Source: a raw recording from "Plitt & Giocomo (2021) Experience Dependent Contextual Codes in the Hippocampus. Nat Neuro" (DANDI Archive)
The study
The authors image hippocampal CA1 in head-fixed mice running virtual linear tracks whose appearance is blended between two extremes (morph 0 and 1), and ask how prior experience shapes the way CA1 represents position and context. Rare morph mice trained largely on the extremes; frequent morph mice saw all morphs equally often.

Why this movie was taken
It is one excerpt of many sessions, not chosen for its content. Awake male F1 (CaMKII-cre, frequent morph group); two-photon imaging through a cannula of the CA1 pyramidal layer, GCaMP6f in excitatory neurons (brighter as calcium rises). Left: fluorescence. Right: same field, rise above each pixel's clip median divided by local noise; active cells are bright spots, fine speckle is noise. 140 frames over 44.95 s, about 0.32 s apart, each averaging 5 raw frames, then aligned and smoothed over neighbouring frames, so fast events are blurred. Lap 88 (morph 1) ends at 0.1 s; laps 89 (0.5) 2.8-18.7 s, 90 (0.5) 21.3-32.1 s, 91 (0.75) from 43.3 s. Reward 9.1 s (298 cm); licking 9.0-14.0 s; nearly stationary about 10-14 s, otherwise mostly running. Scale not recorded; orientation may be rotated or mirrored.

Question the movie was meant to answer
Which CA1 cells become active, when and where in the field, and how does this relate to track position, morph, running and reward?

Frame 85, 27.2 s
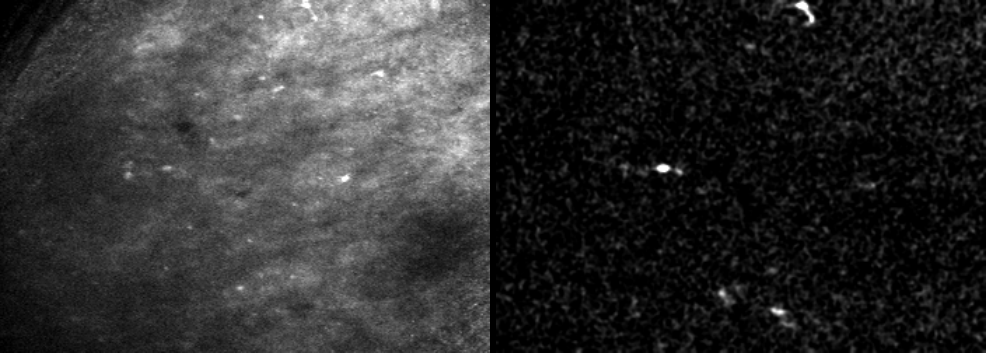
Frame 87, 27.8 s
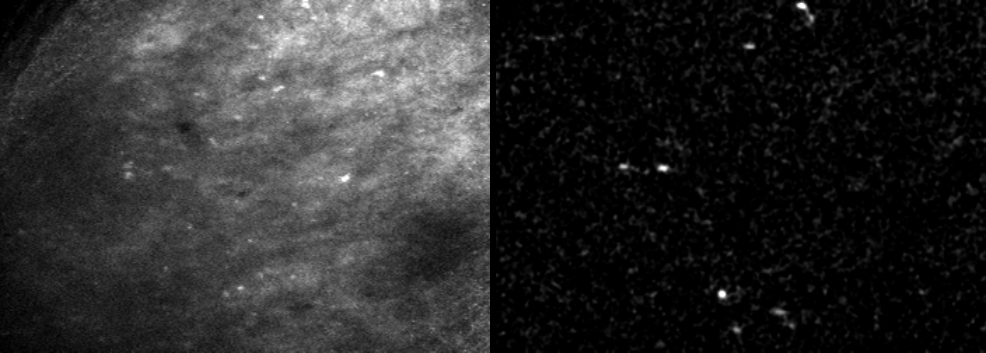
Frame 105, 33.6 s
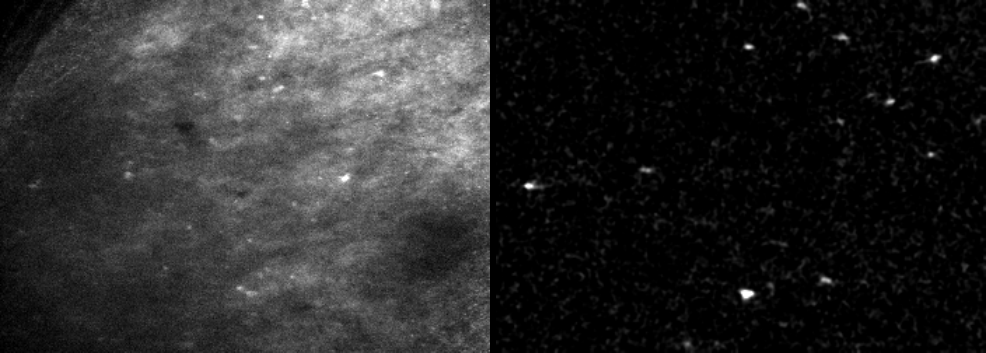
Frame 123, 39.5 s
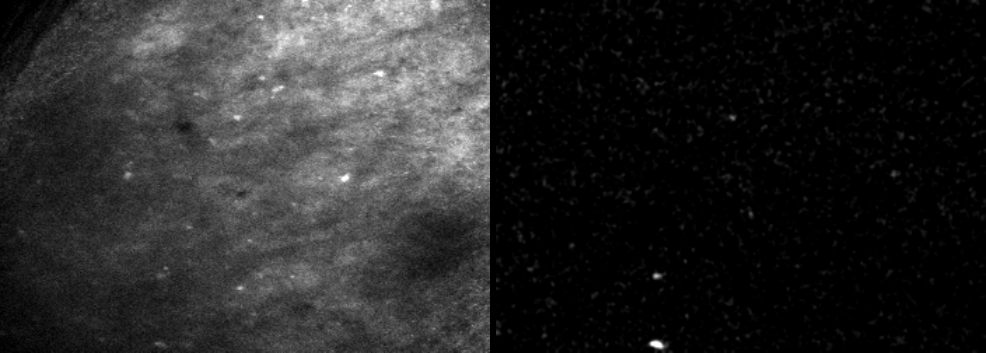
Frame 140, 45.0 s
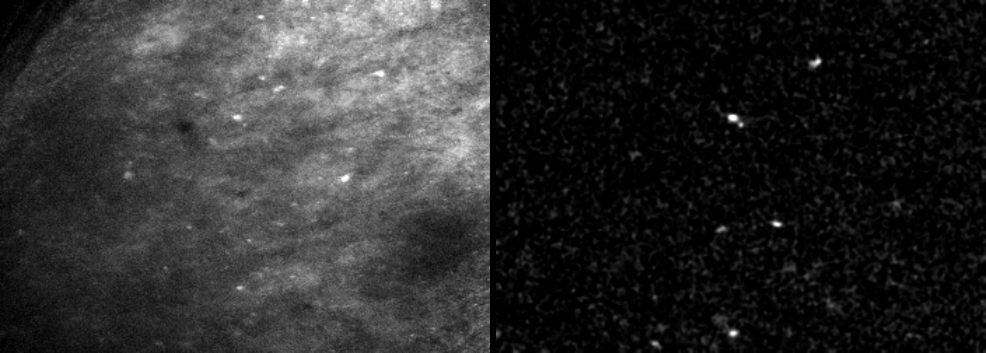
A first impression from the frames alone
Lap-start cells fire in order at the moment the next lap would have been expected. Seen: the gaps before laps 89 and 90 last 2.7 and 2.6 s. After lap 90 no track appears for 11.2 s. About 2.5 s into this gap (34.6 s, frame 108) the upper-edge cell that was strong at lap 89 entry (2.6-2.9 s) is strong again. The close pair then appears by 35.6-35.9 s, about one second after a lap would usually have begun. On lap 89 it was strong by 4.2 s, 1.4 s after entry. Inference: CA1 may have predicted lap onset and started part of an early-lap sequence without the track, as an omission response or internally timed sequence. Internally generated CA1 sequences are established in delay tasks. Against this, the dominant early cell stays silent, the entry cell was silent before lap 90, and the order rests on two sites.

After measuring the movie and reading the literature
Two lap-start sites fire during a long pause
Two hippocampal sites active around the start of one virtual lap lit up again during a long pause, but one had fired before that lap began, the other reliable lap-start cells stayed silent, and the pause followed a lap without reward, after which long pauses were the rule in these clips.

The claim needs whole-session gaps sorted by duration; those are not available, so the direct test was not run. What follows rests on one long gap here and three in two other clips.

Two sites active around the start of lap 89 light up again, in the same order, after lap 90. The events are real: footprints match (r=0.86, 0.89) and mean intensity is flat. Averaging five raw frames and smoothing over neighbours blurs onsets by a few tenths of a second, but cannot create these events or the 0.76 s by which the upper cell precedes lap 89. Excerpting matters more: 45 s cannot show what gap the mouse expected.

The upper cell is not a lap-start cell here. Its calcium reaches half-rise before lap 89 opens, 1.94 s after lap 88 ended, and again 2.26 s after lap 90 ended. Calling it a between-lap cell is also unproven: it skips the second gap, and one cell of 124 repeating in two of three gaps is no more than chance (P about 0.37). The pair half-rises about 0.9 s after each of three lap entries and 2.84 s into the long gap. The lag between sites falls from 1.71 to 0.58 s; two-site order matches by chance half the time.

Of six sites recurring at lap starts, five are silent at the tested time; the pair is the exception. Population activity at 0-3 s after lap entry does not resemble the gap, while laps 89 and 90 resemble each other.

In R4, at most 1 of 38 and 2 of 48 lap-start sites had an onset in the matching window of its two gaps, no more than chance. F1's other session gives 2 of 11 to 4 of 16, P 0.09-0.25 by label shuffle, though P=0.038 by time window. The main clip gives 2 of 14 to 2 of 21, P 0.03-0.33 by threshold, with the prompting sites included. These leave a weak possibility in this mouse.

The gap was probably no surprise. In the supplied times 6 of 6 gaps after a rewarded lap last 1.9-3.1 s and 4 of 4 after an unrewarded lap last at least 6.75 s. Lap 90 had no reward. A later paper of the laboratory (PMC12229899) uses 5-10 s delays after omission or no licking in the zone. That the rule applied here, and that the mouse knew it, is untested; the source paper could not be opened.

That paper already describes sparse CA1 sequences in between-lap periods, and delay-tuned CA1 sequences are known. Nothing firmly new remains.

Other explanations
Chance pairing of two sites chosen after viewing (included in the 90%): overlap 2 of 14 to 2 of 21, P 0.03-0.33 by threshold, with the prompting sites inside the test. | Omitted-lap prediction or internally generated early-lap sequence, 4%: for, order kept, the pair rises 0.24 s after lap 90 end + 2.6 s, F1's other session has weak overlap; against, lag shrinks threefold, 5 of 6 recurring sites silent, R4 at or below chance in 2 of 2 gaps, long gap foreseeable after no reward. | General reactivation of early-lap sites at no particular time in the gap, about 4%: the pair lasts to about 39.5 s; R4 gives 1 and 2 of 20 recurring sites anywhere at 1-8 s. | Motion, focus, neuropil or processing artefact, under 2%: footprints match and mean intensity is flat.

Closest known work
Nearest: PMC12229899 (passages opened), same lab. Same: grey between-lap period, lengthened after omission or no licking in the zone (5-10 s vs 1-5 s); CA1 sequences extend sparsely into it; activity differs after reward and omission. Differs: many laps, moved rewards, no test of a skipped lap start in the passages read. | PMC11956965 (passages opened): CA1 sequences tile odour delays and reflect the expected delay. Differs: odour memory task, cue-set delay. | PMC12712063 (abstract a check, passages): CA1 cells encode time or distance through ramps; integration task. | PMC9636178 (abstract only): lost reward expectation degrades CA1 maps; not lap-start firing. Left as new: only two sites once firing in the original order in a gap after an unrewarded lap, which is not evidence of a new phenomenon.

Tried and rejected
Population-vector match of lap entry to gap time: none at 0-3 s, though the measure recovers laps 89 vs 90 (0.54) and R4 laps 65 vs 66 (0.67); 0.25 at 4-5 s after lap 89 entry against 4-5 s into the gap is a later-lap match, not pursued. Detectors in checks missed the pair, a visible case, so their nulls were set aside; checks recover both sites up to threshold 7. At threshold 8 the pair still counts in the overlap but no longer as a recurring site. Set sizes shift between checks (15 vs 17) because onset times were rounded in a check. Between-lap timing code: not shown, P about 0.37. Repeated time-since-lap-end sequence in R4's two gaps: best r about 0.2, off the diagonal. F1's two sessions were not registered.

